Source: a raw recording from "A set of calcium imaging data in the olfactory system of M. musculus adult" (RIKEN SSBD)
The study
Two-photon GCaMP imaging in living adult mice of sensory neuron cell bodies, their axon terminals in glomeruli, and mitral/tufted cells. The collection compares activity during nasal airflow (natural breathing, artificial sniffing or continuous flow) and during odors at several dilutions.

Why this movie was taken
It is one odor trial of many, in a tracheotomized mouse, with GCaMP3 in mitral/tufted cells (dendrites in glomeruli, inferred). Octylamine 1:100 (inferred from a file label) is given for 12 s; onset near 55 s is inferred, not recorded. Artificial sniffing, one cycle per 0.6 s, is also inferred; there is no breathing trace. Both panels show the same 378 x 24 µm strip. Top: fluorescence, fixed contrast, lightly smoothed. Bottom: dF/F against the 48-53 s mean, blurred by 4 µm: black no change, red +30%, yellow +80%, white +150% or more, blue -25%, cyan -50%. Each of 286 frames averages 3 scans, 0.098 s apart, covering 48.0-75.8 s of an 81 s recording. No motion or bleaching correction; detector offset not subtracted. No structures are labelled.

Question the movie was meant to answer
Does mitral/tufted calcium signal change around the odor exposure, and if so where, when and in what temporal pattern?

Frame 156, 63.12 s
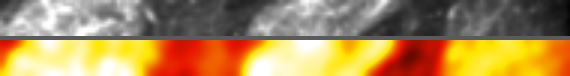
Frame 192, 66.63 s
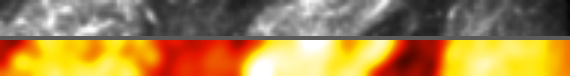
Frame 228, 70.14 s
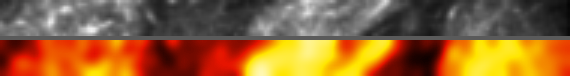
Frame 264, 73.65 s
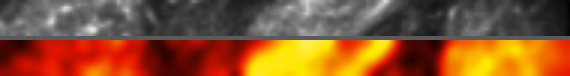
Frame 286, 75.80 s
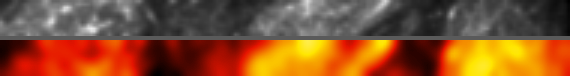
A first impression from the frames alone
Tufts hold a high calcium level after odor offset without following sniffs. Seen: after the inferred offset near 67 s this neuropil loses its beats over about three sniffs, yet stays near 75-80% until about 72.5 s and near 65-70% at the end. In the same seconds the central patch still beats on a slowly falling level. Indicator decay alone is unlikely because GCaMP3 falls much faster during central beats. Lingering odor carried by sniffs should keep beats. Inference: unpaced receptor-neuron firing, a persistent tuft depolarization sustained inside the glomerulus, or slow calcium removal. A network-held state after the odor would be a short afterimage of the stimulus.

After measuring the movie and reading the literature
Bulb patch stays bright, loses sniff rhythm
After a strong smell apparently stops, one patch of a mouse's olfactory bulb loses its sniff rhythm within about three sniffs yet keeps most of its calcium signal for at least eight seconds while a neighbouring patch keeps pulsing; this happened in 4 of 4 trials of one field, but whether it is continuing activity or slow calcium removal is untested.

What cannot be settled comes first. No movie here shows receptor terminals, glutamate, stopped airflow or a calcium-insensitive dye, so the cause of the effect is untested.

What is seen is firm within its limits. Two patches of presumed mitral/tufted neuropil, central and right, followed the artificial sniffs (about 0.60 s) during octylamine. When the odor should have ended, near 67 s, the right patch lost its sniff-sized swings over about three sniffs. Its level barely fell: about 87% dF/F before, 81% during 68.5-72.5 s, 70% at the end, from displayed colours. The central patch kept 51-62% of its beat size, the right 9-20%, in 4 of 4 trials. These are repeats of one field, presumably one animal, with no blank or other odor. Motion, clipping, frame averaging and cancelling of out-of-phase regions do not explain it. The right patch's small pre-odor sniff beats do not visibly return in that time either, though this is close to noise.

One correction: a slow tail is also present in the central patch (63-69% of its earlier mean at the end, against 70-80%). The contrast is mainly the missing beats.

Does the plateau mean continuing activity? In favour, a single decaying pool fails in all four trials: between sniffs the patch fell rapidly through the level it later holds. In three of four trials the plateau lies above the last two troughs; trial 2 fails, and the still-beating central patch often passes too, so that test is weak. Against, a passive model with a fast pool and a slow one of 40-80 s, with no input after 68.6 s, reproduces the plateau within about 0-4%. I still slightly prefer continuing entry (55%), because such slow clearance is long, but slow removal (40%) stands.

If entry continues, its source is open. The reader excluded lingering odor because it should beat. That does not follow: glutamate imaging shows some glomeruli with tonic drive while others follow breathing, for the same odor (PMC8059884). Activity sustained within the bulb is also possible (PMC6597857).

The nearest paper opened, PMC13066794, already reports mitral/tufted activity outlasting odors by tens of seconds. What remains is the contrast of two patches, one paced and one flat, after the same odor. Two older papers with closer titles, and the likely source paper, could not be read. Receptor-terminal or glutamate imaging after offset, and stopping airflow during the plateau, would decide.

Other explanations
1. Slow calcium removal or a slow compartment beneath fast beats, with little or no input after offset (about 40%). For: the passive two-pool fit in 4 of 4; slow tails in both patches; right ramps up during odor (117 to 161 in trial 1); tail tau 26-47 s. Against: needs 40-80 s clearance; left decays faster (tau 5-12 s); leaves +4.4% unexplained in trial 1.
2. Persistent depolarization or discharge generated within the glomerulus (about 20%, part of the 55%). For: one patch goes flat while the other beats. Against: nothing here separates it from tonic receptor input.
3. Offset misplaced, or falling concentration abolishing rhythm but leaving tonic drive (misplacement about 3%). Times are unrecorded, but 12 s after measured onsets (55.1-55.5 s) is 67.1-67.5 s, where beats collapse in 4 of 4.
4. Motion, bleaching, saturation, averaging or spill (under 2%). Against: stable registration, no clipping, tile test, and spill from central would carry its beats.
5. Sniffing stopped: against, central beats persist.

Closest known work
Nearest opened: PMC13066794, mouse M/T dendrite GCaMP6f across glomeruli; odor-specific activity persists up to 50 s after odor, called an afterimage. Same: persistent post-odor glomerular M/T signal. Differs: ON and OFF ensembles mostly exclusive; no sniff-cycle comparison in the passages read. What is left as new: after the same odor, one patch keeps its level without sniff beats while another in the same field keeps beats.
PMC8059884 (opened): glutamate onto M/T dendrites; some responses decay slowly after offset and many are tonic without respiratory coupling, differing between glomeruli for one odor. Differs: no beating-to-tonic switch at offset in the passages read.
PMC6597857 (opened): mitral excitation can outlast receptor input, often beyond 4 s; single sniffs only.
PMC6175855 (opened): neuropil follows the stimulus closely; interneurons and a few mitral signals outlast it; optogenetic.
PMC3578271 (opened): OFF responses in 2% of glomeruli; newly evoked, not held.
PMC7378796 (opened): sniff-locking. PMC4585128 (opened): habituation after 30 s odor. PMC13116878 (opened): airflow-driven basal activity.
Not read: PMC3761593, Patterson 2013 afterimage (refused); Matsumoto 2009, odor-induced persistent discharge of mitral cells (citation only; not found). By title these may be closer.

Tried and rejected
Motion and clipping as causes: rejected. Cancelling of out-of-phase beats by spatial averaging: rejected at tile scale. Single-pool decay as complete explanation: rejected in 4 of 4; passive two-pool decay: NOT rejected, and this lowered my probability. Plateau-above-trough test: 3 of 4, and not specific because central often shows it. Residual right beat with shifted phase: pooled 1.3% at +86 degrees, phases spread +39 to +119, near noise, not claimed. Central beat phase advances by tens of degrees after offset in all trials: noted, no breathing trace to interpret it. Edge ROI: black-clipped. Raw F0 between trials as a test of recovery: not used, display scaling unknown.

